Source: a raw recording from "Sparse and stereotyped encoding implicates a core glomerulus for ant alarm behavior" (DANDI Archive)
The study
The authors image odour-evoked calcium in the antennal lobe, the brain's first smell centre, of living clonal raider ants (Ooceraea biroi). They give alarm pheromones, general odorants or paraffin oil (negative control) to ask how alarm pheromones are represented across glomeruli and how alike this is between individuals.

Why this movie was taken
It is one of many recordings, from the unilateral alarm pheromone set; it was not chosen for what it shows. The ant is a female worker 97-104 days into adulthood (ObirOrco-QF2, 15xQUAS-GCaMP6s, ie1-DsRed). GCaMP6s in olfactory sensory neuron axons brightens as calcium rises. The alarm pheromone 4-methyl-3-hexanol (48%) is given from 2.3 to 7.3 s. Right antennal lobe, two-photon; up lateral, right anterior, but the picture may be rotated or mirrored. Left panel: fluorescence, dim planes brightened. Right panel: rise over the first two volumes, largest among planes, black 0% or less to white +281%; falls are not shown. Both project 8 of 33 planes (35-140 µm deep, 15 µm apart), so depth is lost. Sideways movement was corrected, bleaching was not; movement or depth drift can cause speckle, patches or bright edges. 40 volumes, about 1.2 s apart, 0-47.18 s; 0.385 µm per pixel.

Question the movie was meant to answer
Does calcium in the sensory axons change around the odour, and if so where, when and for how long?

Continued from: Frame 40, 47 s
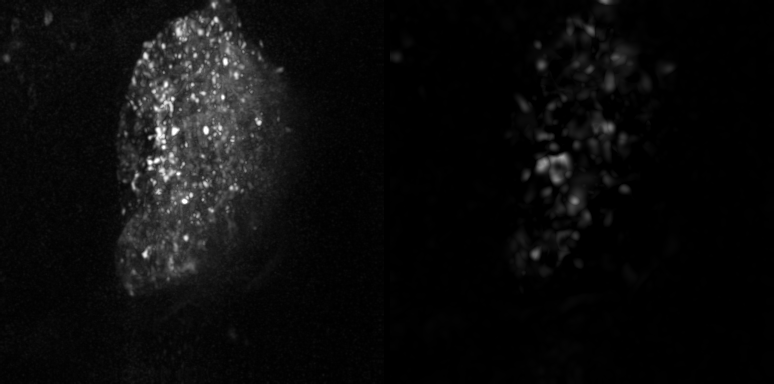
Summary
Olfactory sensory neurons carry smell from the antenna into the antennal lobe, where axons sharing a receptor generally converge on one glomerulus. When an odour opens receptor–Orco channels, the neurons fire, and calcium entering their terminals brightens GCaMP6s and drives transmitter release. At 0 s the terminals were at rest. Scattered rises at 5 s were mostly movement. From 6–7 s, 4-methyl-3-hexanol recruited discrete glomeruli: one probably lateral, and two along the probably anterior side. Medial glomeruli were clearer by 10 s. The strongest anterior glomerulus saturated the rise panel at 10–12 s, after the nominal end of the pulse, then fell in steps from 13 s, to about 165% above baseline at 19 s, 90% at 27 s, 50% at 33 s and a crescent of about 25% at 39 s. By 46–47 s it could not be told from surrounding flecks. The lobe repeatedly shifted in depth, but at 40–47 s it returned to nearly its 12–19 s view, where the anterior partner showed no remaining rise and the medial pair very little.

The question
Largely answered. Calcium clearly rises in a few compact groups of sensory terminals after the odour starts: almost nothing at 0 s, clear patches at 6–7 s, and a peak around 10–12 s. The strongest is an anterior glomerulus, joined by its anterior partner, a lateral glomerulus and a medial pair. Matched views at 22, 25, 29 and 39 s show real decline in the strongest, roughly halving every seven seconds. The 12–19 s and 40–47 s views show that every responding site lost most or all of its rise. Bleaching, about a fifth by the end, is too small to explain this. The peak height, the exact number of responding glomeruli and the last small remainder stay unresolved because of saturation, sparse planes, depth shifts and bleaching. In a second trial of this ant with the same odour the same sites rose in the same order, whereas isopropanol did not excite the strongest glomerulus. The lateral site rose weakly with isopropanol too, though amid movement. No paraffin oil trial was available.

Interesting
1. The strongest response grew after the nominal pulse ended and outlasted it by about 30 s, and the repeat trial shows a similarly long tail. Lingering odour, prolonged firing or slow calcium clearance could explain this. The long tail is fairly certain; its cause is not. Measuring odour at the antenna while recording sensory spikes would separate these.

2. The strongest glomerulus repeatedly looked ring-like in one position and filled in another, suggesting that sensory terminals concentrate in an outer rind, perhaps leaving the core to other neurons. I am moderately sure. Dense optical sections or electron microscopy, with sensory and projection neurons labelled separately, would test it.

3. Displaced neuropil can imitate a response. A mid-lobe ring and bead stayed bright at 41–47 s, but they were as bright at 12–19 s, and in two other trials of this ant, one with isopropanol, they were already raised at odour onset. I am fairly sure they reflect depth shifts rather than firing. The shifts occur with either odour and can precede any response, so they give no evidence of alarm; body movement or haemolymph pumping is a guess. Recording a calcium-independent structural marker and body movement together would test it.

